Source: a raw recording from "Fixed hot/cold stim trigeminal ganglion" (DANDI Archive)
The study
Larval zebrafish are imaged by two-photon microscopy while the water flowing past them is warmed and cooled in a fixed sequence, to ask how neurons of the trigeminal ganglion, which holds the somatosensory neurons of the head, respond to hot and cold. The archive also names the lateral hypothalamus as a target.

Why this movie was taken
It is one of several planes from fish 97 (index 0; 6 days old, nac -/-, Elavl3-H2B:GCaMP6s), each with its own run of the sequence; not chosen for what it shows. The plane is aimed at the trigeminal ganglion but may include neighbouring brain and ganglia; no structure is labelled. Grey is nuclear GCaMP6s in neurons, brighter as calcium rises. Single panel, 0-1073 s, 198 frames, each averaging 13 raw frames (5.4 s), so brief events are blurred. Pixel 0.434 µm, field about 167 µm; fixed contrast, smoothed, no motion or bleaching correction. Sideways or depth shifts can mimic activity. Water temperature: 24.7 °C at 0 s, 19.2 at 79 s, 25.2 at 116 s, 30.6 at 173 s, 28.7 at 195 s, 33.7 at 226 s, about 32 until 319 s, 19.1 at 416 s, 18.4 at 499 s, 24.8 at 543 s, 25.6 at 628 s, 32.0 at 663-735 s, 24.5 at 869 s, 18.8 at 925 s, 18.4 at 971 s, 28.5 at 1023 s, 25.6 at 1053 s, 31.2 at 1073 s.

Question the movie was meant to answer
Does fluorescence in any nuclei change with warming or cooling, where and when, and can it be told from tissue movement?

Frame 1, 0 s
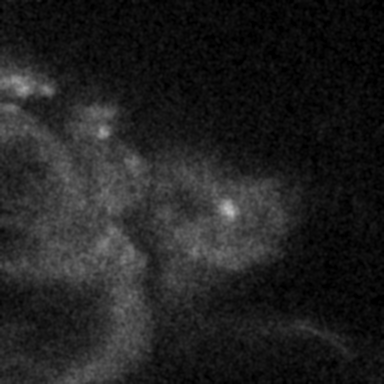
The trigeminal ganglion, just outside the brain between eye and ear, holds the somatosensory neurons of the larva's head. In other work, each sends one branch into the skin, where temperature-gated channels depolarise the endings, and another into the hindbrain, which passes the message toward circuits that steer behaviour. TRPV1 is the likelier heat channel: the zebrafish protein opens near 28 °C and its loss changes thermal preference, whereas removing TRPA1 changes little [PMC10581778]. Spiking lets calcium into the cell, and some reaches the nucleus, where H2B-tethered GCaMP6s brightens and then fades over seconds. The reporter therefore gives a slow, smoothed account of firing, and the experiment asks which neurons follow warmth, cold or the change itself.

At 24.7 °C, before the first cooling, most of the tissue glows dimly and evenly, as expected of largely quiet neurons. The broad, curved bands are probably densely packed brain cell bodies around darker neuropil, where nuclei are scarce. The rounded cluster beside them, across a dark cleft, may be a cranial ganglion, possibly the trigeminal. One nucleus there stands out, as do another in the smaller group near the brain's edge and a strip at its outer margin. These cells may be firing spontaneously, or may simply carry more indicator; a single frame cannot separate the two.

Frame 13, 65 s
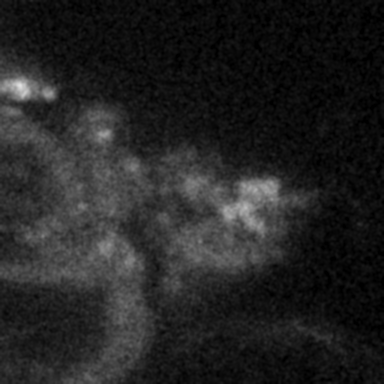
A subset of neurons in the putative trigeminal cluster appears to switch on as the water falls toward 19.2 °C, the pattern expected of cold-responsive cells. A patch at the cluster's outer edge brightens faintly by 44 s, near 23 °C, and clearly by 54 s. By 65 s, cells beside the persistently bright nucleus have joined it, along with a weaker group nearer the brain, while the rest of the cluster stays dim. The strip at the brain's outer margin climbs over the same period, so it too may respond to cooling. The staggered recruitment could reflect different cooling thresholds, blurred by the slow nuclear signal. What gates cold here is uncertain: fish lack TRPM8, the main mammalian cold channel [PMC10581778].

The tissue has shifted by less than 2 µm, too little for sideways motion to explain the patch. However, a faint extension appears beyond the cluster and a curved fibre fades, so a depth shift may be contributing. Recurrence at later coolings would be the test. The first bright nucleus was already bright before these cells joined, so it is probably tonically active or indicator-rich.

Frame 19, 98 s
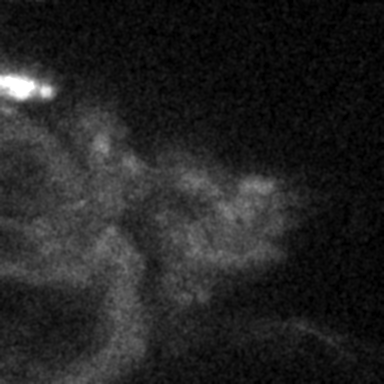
Cooling recruits more of the putative trigeminal neurons until the water bottoms out near 19 °C at 79 s, and the response subsides as it rewarms. The group nearer the brain, weak at 65 s, is bright by 76-82 s, a cell between it and the outer patch peaks near 87 s, and a neuron at the brain's edge brightens over the same period. These different time courses within one cluster favour real activity over movement. Late peaks probably reflect higher cooling thresholds plus slow nuclear calcium, which outlasts firing.

Fading is under way by 93 s, as expected if cold drive is ending. The sharper drop by 98 s is less trustworthy: the cluster's texture changes and two nuclei appear at its lower edge, so the plane has probably shifted in depth. The persistently bright nucleus no longer stands out, so calling it tonically active or indicator-rich is now uncertain.

The strip at the outer margin has climbed throughout the cooling, more than doubling since 44 s, and keeps rising until about 98 s, nearly 20 s after the coldest water. It is most simply a slow cold response, either relayed or integrating cold over tens of seconds.

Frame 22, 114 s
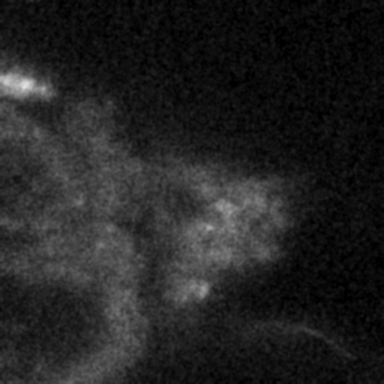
The cold-activated neurons return toward baseline as the water rewarms to about 25 °C, probably because their drive has ended and nuclear calcium is clearing. The putative trigeminal cluster's outer patch loses its distinct bright cells by 103 s, while the nucleus at the brain's edge is near background by 103-114 s. The outer-margin strip now follows them, losing about 40% of its brightness between 98 and 114 s, as expected of a delayed cold response.

Other cells brighten: the pair of nuclei at the cluster's lower edge climbs from 98 s through 114 s, and central cells stand out by 114 s, among them apparently the nucleus that was bright at the start. The pair may respond to rewarming or to release from cold. However, the cluster's texture keeps changing while the neighbouring brain bands keep similar brightness, so cells may be entering the focal plane, and only recurrence would settle it.

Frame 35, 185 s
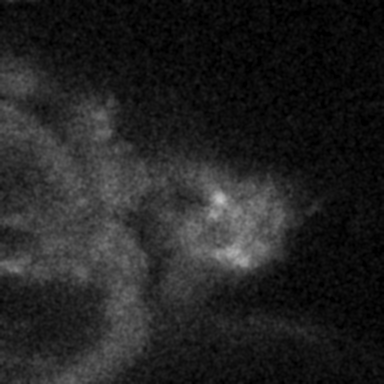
The outer-margin strip switches off as the water turns warm, while the putative trigeminal cluster stays mostly quiet until its first hot peak. The strip settles by 136-153 s at about the brightness it had at the start, then drops to background by 169 s as the water passes 29-30 °C. It therefore probably tracks coolness itself, and was already partly driven at 24.7 °C.

The lower-edge pair fades by about 136 s, when rewarming has stalled near 24-25 °C, which fits a brief response to warming or release from cold, though movement through focus remains possible. The central nucleus that was bright at the start stays bright until about 153 s.

By 180 s a nucleus beside the cluster's dark gap is bright, and by 185 s a group along its lower outer edge joins. These cells may need roughly 30 °C to fire, with slow nuclear calcium delaying the signal, or may respond to the drop that follows. A few nuclei beside the brain neuropil also brighten, possibly downstream neurons.

However, the brain slips by nearly 2 µm as the water warms and moves partly back by 185 s, and a faint extension reappears beyond the cluster, so refocusing may contribute.

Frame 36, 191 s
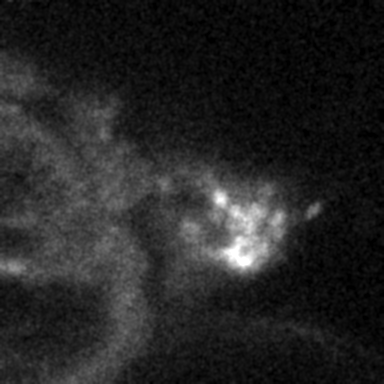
Much of the putative trigeminal cluster now fires together: within one 5.4 s frame, the lower outer group brightens strongly, the nucleus by the dark gap intensifies, and central and outer-edge cells join. Darker areas persist among them, so recruitment is selective. Neighbouring brain bands do not brighten, and the main cells stay in place, so calcium entry explains this better than sideways motion.

The burst follows the hot peak, as water cools slightly from 30.6 °C at 173 s toward 28.7 °C at 195 s. Delayed heat responses, amplified by nuclear calcium accumulation, are plausible, but so is a reaction to falling temperature. A struggle exciting touch-sensitive neurons could also recruit many cells at once.

A depth shift may still contribute, since the cluster's texture sharpens. The extension beyond it now looks like a compact body about 7 µm long, probably an isolated neuron that may itself be active, so my use of its reappearance as a depth marker was weak.

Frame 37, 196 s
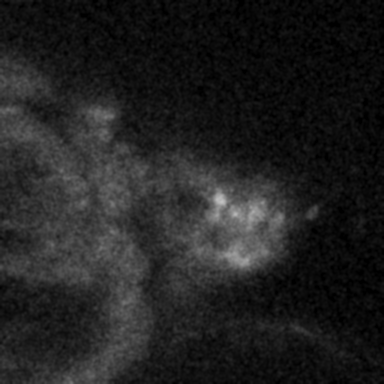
The putative trigeminal neurons fall back from their burst as the water reaches about 28.9 °C. The lower outer group loses roughly three quarters of its extra brightness in one frame, while the nucleus by the dark gap and several central cells dim less. Unequal decay could mean that firing stopped sooner in some cells. The speed does not rule out calcium clearance: another nuclear GCaMP halves in about 2 s after brief firing [PMC4244806], so a short burst could mostly fade within one 5.4 s frame.

Movement in depth may still steepen the drop: a nucleus on the cluster's brain-facing side disappears, as do the bright cells beside the brain neuropil, the texture blurs, the isolated body beyond the cluster shrinks and dims, and the brain moves back by about 1 µm. A struggle could produce both, exciting touch-sensitive neurons while it displaces the tissue.

A small group at the brain's edge brightens instead. It may be responding to the slight cooling, or may have just entered focus.

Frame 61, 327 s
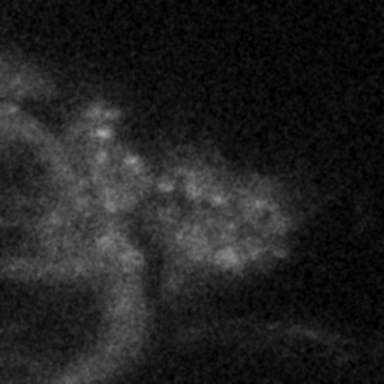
Heat-phase activity in the putative trigeminal cluster comes as repeated short bursts, not a steady response. As the water climbs to 33.7 °C, the lower outer group flares at 207, 223 and 234 s and is dim in between, never as bright as at 191 s despite hotter water. The nucleus by the dark gap, dim by 212-218 s, joins at 223 s, is dim at 229 s and is brightest at 240 s before fading by 251 s. Bursts during the rise show that falling temperature is not required. The weaker repeats could reflect channel desensitisation, or bouts of struggling that recruit touch-sensitive cells irregularly; brief focal changes may exaggerate them.

Under the long plateau near 32 °C the pattern shifts. The nucleus bright since the start goes dark by about 283 s, while a cell at the cluster's outer edge climbs gradually from about 283 to 310 s, the clearest candidate for a sustained heat response, and a lower-edge nucleus stands out at 305-310 s.

By 321-327 s several nuclei stand out along the cluster's brain-facing margin and the neighbouring brain edge. Some began to brighten by 310 s, before the water fell, so cooling alone cannot explain them, and a depth shift may contribute.

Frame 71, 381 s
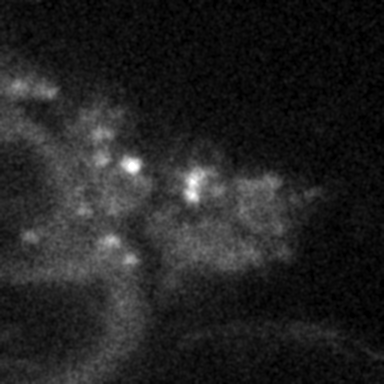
Cooling again drives a selective set of neurons, and this recurrence makes cold-evoked activity the best explanation. The brain-facing group in the putative trigeminal cluster and the brain-edge nucleus, which appear to be those active in the first cooling, brighten at 332 s, dip, then rise steadily from 343 to 381 s. Most of the cluster stays dim and the brain bands do not brighten, so sideways movement cannot explain this climb.

The rise begins when the water has only reached about 30 °C, within some 15-25 s of leaving its plateau. These cells therefore probably follow falling temperature rather than a fixed cold threshold, which weakens my earlier threshold explanation. Accumulating nuclear calcium would stretch their rise.

Two nuclei along the brain's margin climb from about 332 s and are distinct by 354-365 s, and scattered brain cells join by 381 s, possibly downstream neurons. The outer strip starts to rise only from about 370 s, near 25 °C, in keeping with a response to coolness itself.

Several of the cluster-margin nuclei seen at 327 s vanish by 338 s as the texture changes, so they were probably a focal effect, unlike the brain-edge nucleus, which persists.

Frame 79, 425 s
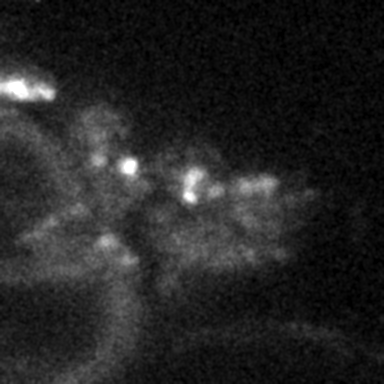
The cold response broadens as the water reaches about 19 °C, with different neurons joining at different stages. The brain-edge nucleus and the putative trigeminal cluster's brain-facing group stay bright, while the outer-edge patch, faint from about 376 s near 24 °C, is distinct by 409 s and brightest at 425 s, together with the cell between them. This reverses the first cooling's order, when the outer patch led. Starting from 32 °C rather than 24.7 °C could explain it: the brain-facing cells probably follow the fall itself, whereas the outer patch begins near 23-25 °C in both coolings and strengthens toward the coldest water, so a temperature threshold remains plausible for it.

The outer-margin strip climbs steadily from 381 s and becomes very bright by 425 s. This second rise during cooling strengthens a slow cold response, direct or relayed.

A line of cells beside the brain neuropil emerges as the brain-margin pair, at its peak near 403 s, begins to dim. Modest tissue movement probably contributes there, but it cannot readily explain the strip's gradual rise.

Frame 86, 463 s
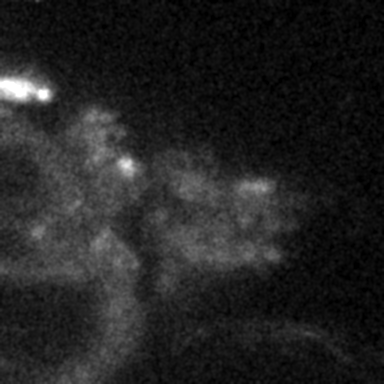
The brain-facing neurons of the putative trigeminal cluster switch off while the water stays cold, recorded at 19.1 °C at 416 s and 18.4 °C at 499 s. Still bright at 436 s, they fade through 447 and 452 s to little more than background by 463 s, as does the cell between them and the outer patch. They probably signal falling temperature and adapt once it levels off, through channel inactivation or reduced excitability, with nuclear calcium clearance stretching the decline. The fade after the first cooling therefore need not have required rewarming, as I had assumed.

The outer-edge patch remains clearly bright, consistent with more sustained cold coding, while the brain-edge nucleus dims only partly. The outer-margin strip also stays very bright, so it may carry a sustained, possibly relayed, cold signal.

The brain-margin pair fades smoothly alongside the brain-facing cells, so it probably follows the fall in temperature too. The small group at the brain's edge changes texture and the brain slides by a micron or so, so depth drift may add to the losses. Still, the smooth fade beside a persistent patch suggests that adaptation contributes.

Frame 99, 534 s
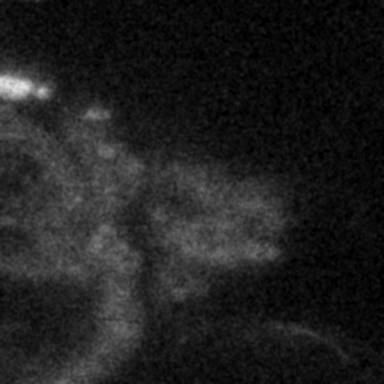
The remaining cold-activated neurons wind down in two steps, probably adapting first and then losing their drive as the water rewarms from 18.4 °C at 499 s to 24.8 °C at 543 s. In the putative trigeminal cluster, the outer-edge patch already weakens by 485-501 s, and its distinct cells are gone by 523 s. My description of it as sustained cold coding was therefore too strong: it adapts, only more slowly than the brain-facing group. The brain-edge nucleus outlasts it, fading gradually to near background by 534 s, much as it did after the first cooling.

The outer-margin strip stays very bright until 523 s and dims only by 534 s, so it follows the cold period more closely, though display saturation may hide earlier decline.

At 534 s, cells emerge below the cluster, reminiscent of the lower-edge pair during the first rewarming. They could respond to release from cold, but cluster texture and the small brain-edge group change too, so a depth shift remains at least as likely and may exaggerate the final losses.

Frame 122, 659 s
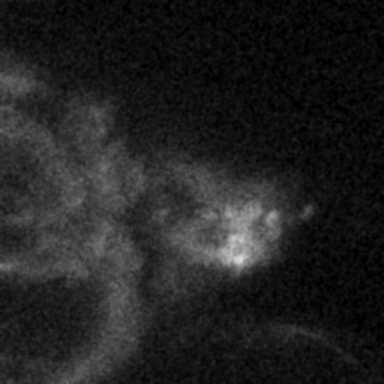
Heat appears to switch on a large subset of the putative trigeminal neurons. The cluster is mostly quiet while the water stays near 25 °C, apart from a weak, brief brightening of a few lower cells at 615 s. By 659 s its lower outer group is strongly active, nearly three times brighter than one frame earlier, as the water climbs from 25.6 °C at 628 s to about 31.5 °C. This is roughly the set that burst at 191 s and more weakly at 207, 223 and 234 s. A strong response after minutes of cool and mild water fits recovery from desensitisation, probably of TRPV1-like heat channels, but the abrupt onset would also fit a bout of struggling provoked by heat.

The isolated body beyond the cluster reappears too, while the brain bands stay even and barely move sideways, so any focal contribution would have to be brief.

The outer-margin strip fades steeply from 534 to about 577 s, then lingers just above background until renewed warming removes the rest around 654 s, as expected if its cold drive has ended and calcium is clearing.

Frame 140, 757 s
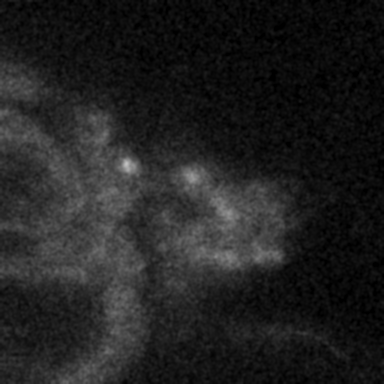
Under steady heat the putative trigeminal neurons fire in short bursts, and cooling-sensitive cells take over once the warm plateau ends. The lower outer group is already dimmer at 664 s, flares more strongly at 675 s, drops in the next frame and rebounds weakly at 692-697 s. It then stays fairly quiet until 735 s, the last moment at 32 °C, when it bursts again together with central cells, the isolated body and part of the brain-facing group. Bursts and pauses at constant temperature suggest irregular recruitment, perhaps with bouts of struggling, rather than a simple adapting heat response. A cell at the outer edge behaves differently: it climbs steadily from about 697 to 735 s and is lost by 746 s as cooling starts, much as it climbed in the earlier hot plateau, so it may signal sustained heat.

The brain-facing cells, raised by the 735 s burst, dip and then strengthen again by 757 s, when the brain-edge nucleus, emerging from 752 s, is bright. These appear to be the cells active in the earlier coolings. The water is still near 30.7 °C, so this third recurrence strongly favours detection of falling temperature over a cold threshold. The staggered onset and dim brain bands favour activity over movement.

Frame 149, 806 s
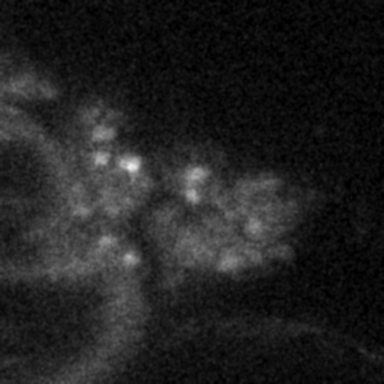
Continued cooling recruits neurons in succession as the water falls from about 30.7 °C at 757 s to about 26 °C at 806 s, still far above the earlier cold trough. The brain-edge nucleus strengthens to about 795 s and remains bright. Two nuclei in the small group beside it emerge by 773 s. In the putative trigeminal cluster, the leading brain-facing cell stays active and one just beneath it climbs from 773 to 806 s. This supports sensitivity to falling temperature, with staggered onsets probably reflecting different sensitivities and slow nuclear calcium.

The diagonal row toward the cluster's centre instead fades by 784 s, so some cells may adapt even as cooling continues, or leave focus. A pair along the brain's margin becomes distinct by 806 s, much as in the second cooling, possibly as downstream neurons. The outer-margin strip shows little rise so far, consistent with its need for cooler water.

The cluster's texture sharpens and the curved fibre shifts, so gradual tissue movement may exaggerate some new arrivals. An outer-cluster nucleus distinct by 795 s climbs gradually from about 773 s, which fits activity better than a sudden change of focus.

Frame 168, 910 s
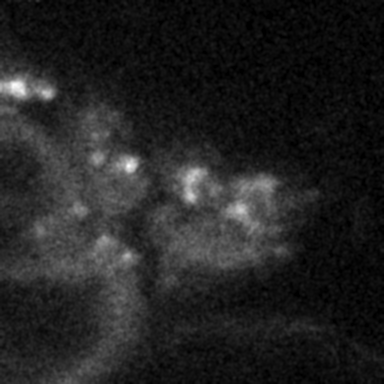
Falling temperature re-engages the brain-facing neurons after a pause. In the putative trigeminal cluster they fade between 822 and 839 s and stay weak while cooling slows to a crawl, from 25.8 °C at 809 s to 24.5 °C at 869 s; they then strengthen slightly by 893 s and strongly by 910 s as the water drops toward 18.8 °C at 925 s. The brain-edge nucleus dips and recovers too, beginning at about 877 s. Near 25 °C these cells fell silent, then answered the renewed fall, which is good evidence that they track the rate of cooling and adapt.

The outer-edge patch, which shows only a small bump near 812-822 s, strengthens by 888-893 s, near 22 °C, and brightens with inner neighbours by 910 s. This supports a threshold in the low to mid 20s. The outer-margin strip instead rises through 817-833 s as the water nears 25 °C, holds that level during the pause, and climbs again from 893 s, as a signal of how cold it is would.

The brain-margin pair fades and returns in parallel, and one small brain-edge group stays bright, so focus alone does not explain the dip; dim neighbouring tissue argues that the selective 910 s rise is mainly calcium.

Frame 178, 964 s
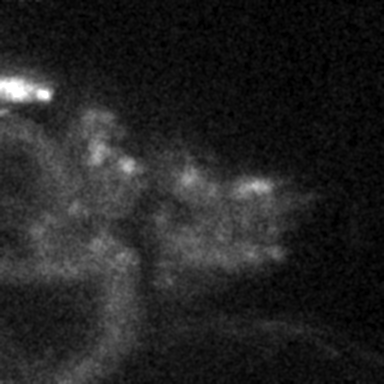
The putative trigeminal neurons answer the onset of cold strongly, then most adapt while the water stays near 18.4-18.8 °C. The brain-facing group peaks around 920-926 s as the fall ends, is dimmer by 937 s and is weak by 964 s. The cell between it and the outer patch joins by 920 s and fades after 937 s, and the inner pair declines smoothly from about 931 to 964 s. The outer-edge patch instead remains bright, peaking near 948 s, and the brain-edge nucleus dims only partly, repeating the second cooling's order and supporting fast- and slow-adapting cell types. The outer-margin strip climbs to a plateau by 937 s, again outlasting the fast cells, as a sustained or relayed cold signal would.

Between 937 and 948 s the brain-margin pair fades and the small brain-edge group changes texture, so a depth shift may have hastened some losses. A similar shift occurred in the second cold period, and the brain moves with temperature by up to about 2 µm, so recurrence alone is a weaker test than I assumed. The smooth dimming that precedes the shift, and the persistent patch, still favour adaptation.

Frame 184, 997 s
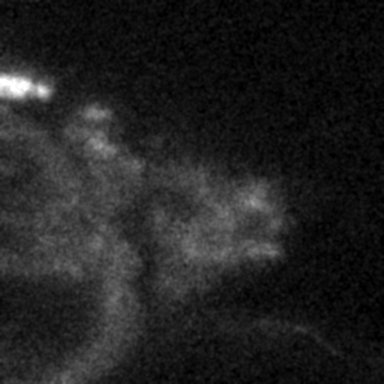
The remaining cold-activated neurons wind down around the start of rewarming, somewhere between 18.4 °C at 971 s and 28.5 °C at 1023 s. In the putative trigeminal cluster, the outer-edge patch stays distinct to about 975 s, dims by 980-986 s and is lost by 991 s. The brain-edge nucleus fades more smoothly, nearly reaching background by 997 s, and the weak brain-facing cells disappear too. The patch has lasted about as long as in the second cold period, so slow adaptation may contribute alongside loss of cold drive. The outer-margin strip remains very bright, again outlasting the others, though saturation could hide an early decline.

By 991-997 s the cluster's texture changes, the strip moves by about 2 µm and the small brain-edge group reorganises. Tissue movement therefore probably hastens the final losses, and the nucleus appearing just inside the former patch and the clearer lower outer cells are not yet convincing warming responses. The brain-edge nucleus began fading before this shift, which favours falling calcium.

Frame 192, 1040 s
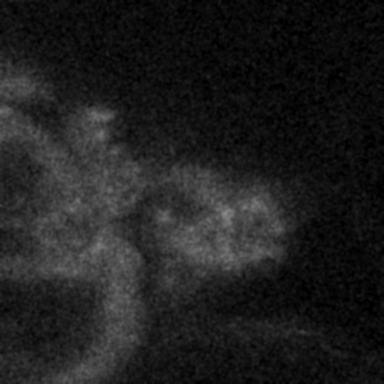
Fast rewarming shuts off the last cold signal and briefly engages another set of putative trigeminal neurons. Several central cells, and the nucleus just inside the former outer patch, climb from about 997 to 1019 s as the water reaches 28.5 °C, then fade by 1040 s as it slips toward 25.6 °C. The brightest lies where a nucleus was bright at the start of the recording. Neighbouring brain bands stay even, so a transient response to warming, or to release from cold, now looks more likely for these cells than I allowed, although the brain sits about 2 µm out of place while they brighten. Central cells also brightened in the first rewarming. The lower outer group shows no burst, consistent with needing roughly 30 °C.

The outer-margin strip falls to half by about 1008 s and is at background by 1024 s, faster than after the second cooling, when the water stopped at 25 °C. Steeper and warmer rewarming probably ended its drive sooner, as expected if it stays partly active near 25 °C but not above about 28 °C. The small brain-edge group reorganises too, so a depth shift may sharpen the loss.

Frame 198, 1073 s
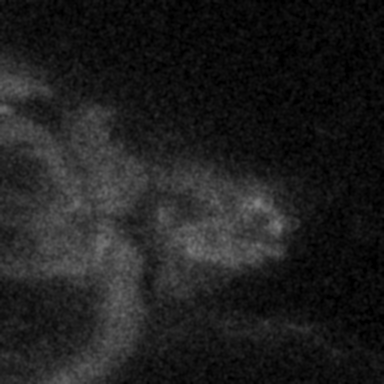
Outer cells of the putative trigeminal cluster brighten as the water heats from 25.6 °C at 1053 s to 31.2 °C at 1073 s, probably the start of another heat response. A spot at the outer edge rises from about 1062 s and is distinct by 1073 s, where the cell that climbed through the two earlier hot plateaus lies. The nucleus just inside the former outer patch brightens with it, but the lower outer group shows no burst. A faint rounded body also appears against the cluster's edge, closer in than the isolated body of the earlier bursts. The small brain-edge group fades and the cluster's texture changes, so temperature-linked movement in depth may bring some cells into focus. The recording ends before persistence can be tested.

Before this, single nuclei in the brain-facing group and at the brain's edge brighten weakly near 1057 s and fade by 1068 s. This follows the dip from 28.5 to 25.6 °C, so it fits sensitivity to falling temperature, though it barely exceeds the noise.

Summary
The somatosensory neurons of the trigeminal ganglion turn skin temperature into firing, which nuclear GCaMP6s reports as slow brightening. In the putative ganglion, separate small sets appear to signal cooling and heating. Brain-facing cells and a brain-edge nucleus brighten as the water falls, at about 65-82, 343-425, 752-822 and 893-926 s. The brain-facing cells fade during steady cold (by 463 and 964 s), and also near 25 °C when cooling slows (839-869 s), so they probably follow the fall and adapt. An outer-edge patch starts near 22-25 °C and outlasts them, which suggests a cooler threshold and slower adaptation. A strip at the brain's outer margin is partly bright near 25 °C, brightest near 18-19 °C and dark above about 29 °C, with a lag of many seconds. In heat, a lower outer group fires short bursts at 191, 207, 223, 234, 659, 675 and 735 s, mostly fading within a frame or two. One outer-edge cell instead climbs through both hot plateaus (283-310 and 697-735 s) and may begin again at 1073 s. Some cells brighten briefly on rewarming, around 114 and 1019 s.

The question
Partly. Cooling-linked fluorescence is the firmest result: the same places brighten in four falls (near 76-82, 381, 757-806 and 910-926 s), with staggered onsets and dim neighbouring tissue, which sideways movement of about 2 µm cannot readily explain. The 463 s frame shows the patch, brain-edge nucleus and strip persisting after the brain-facing cells fade. The strip's cold pattern also appears in two other planes of this fish. Heating responses are less secure. The bursts are selective and the brain bands stay even, but they are irregular at constant temperature, and other planes of the same fish show bursts at different times, once near 25 °C, so struggling or a brief focal shift could cause some of them. The tissue does move with temperature, so recurrence alone is not proof. Without labels, registration or a stable reference signal, individual cells and their anatomical identity remain uncertain.

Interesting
1. Brain-facing neurons respond while the water is still near 30 °C, pause when cooling slows near 25 °C and resume when it quickens, whereas the strip holds its level through that pause. Change and level may be encoded separately. Moderately sure; test with cooling steps of different rates and starting temperatures, imaging volumes.

2. The strip remains bright through long cold, keeps an intermediate level near 25 °C and collapses faster when rewarming goes on to 28 °C (1002-1024 s) than when it stops at 25 °C. It could be a slow relay, a separate ganglion or directly cold-sensitive tissue. Its cold association is fairly secure, its identity unknown; test with anatomical registration, unsaturated imaging and trigeminal ablation.

3. Heat-phase activity takes two forms: synchronous short bursts in the lower outer group, and a slow climb in an outer-edge cell. The bursts may be struggles felt by touch-sensitive neurons and the climb a true heat signal. Confidence is low; test with heat plateaus at several temperatures, trpv1 mutants, paralysed fish, and recordings of tail movement alongside a calcium-insensitive nuclear label.

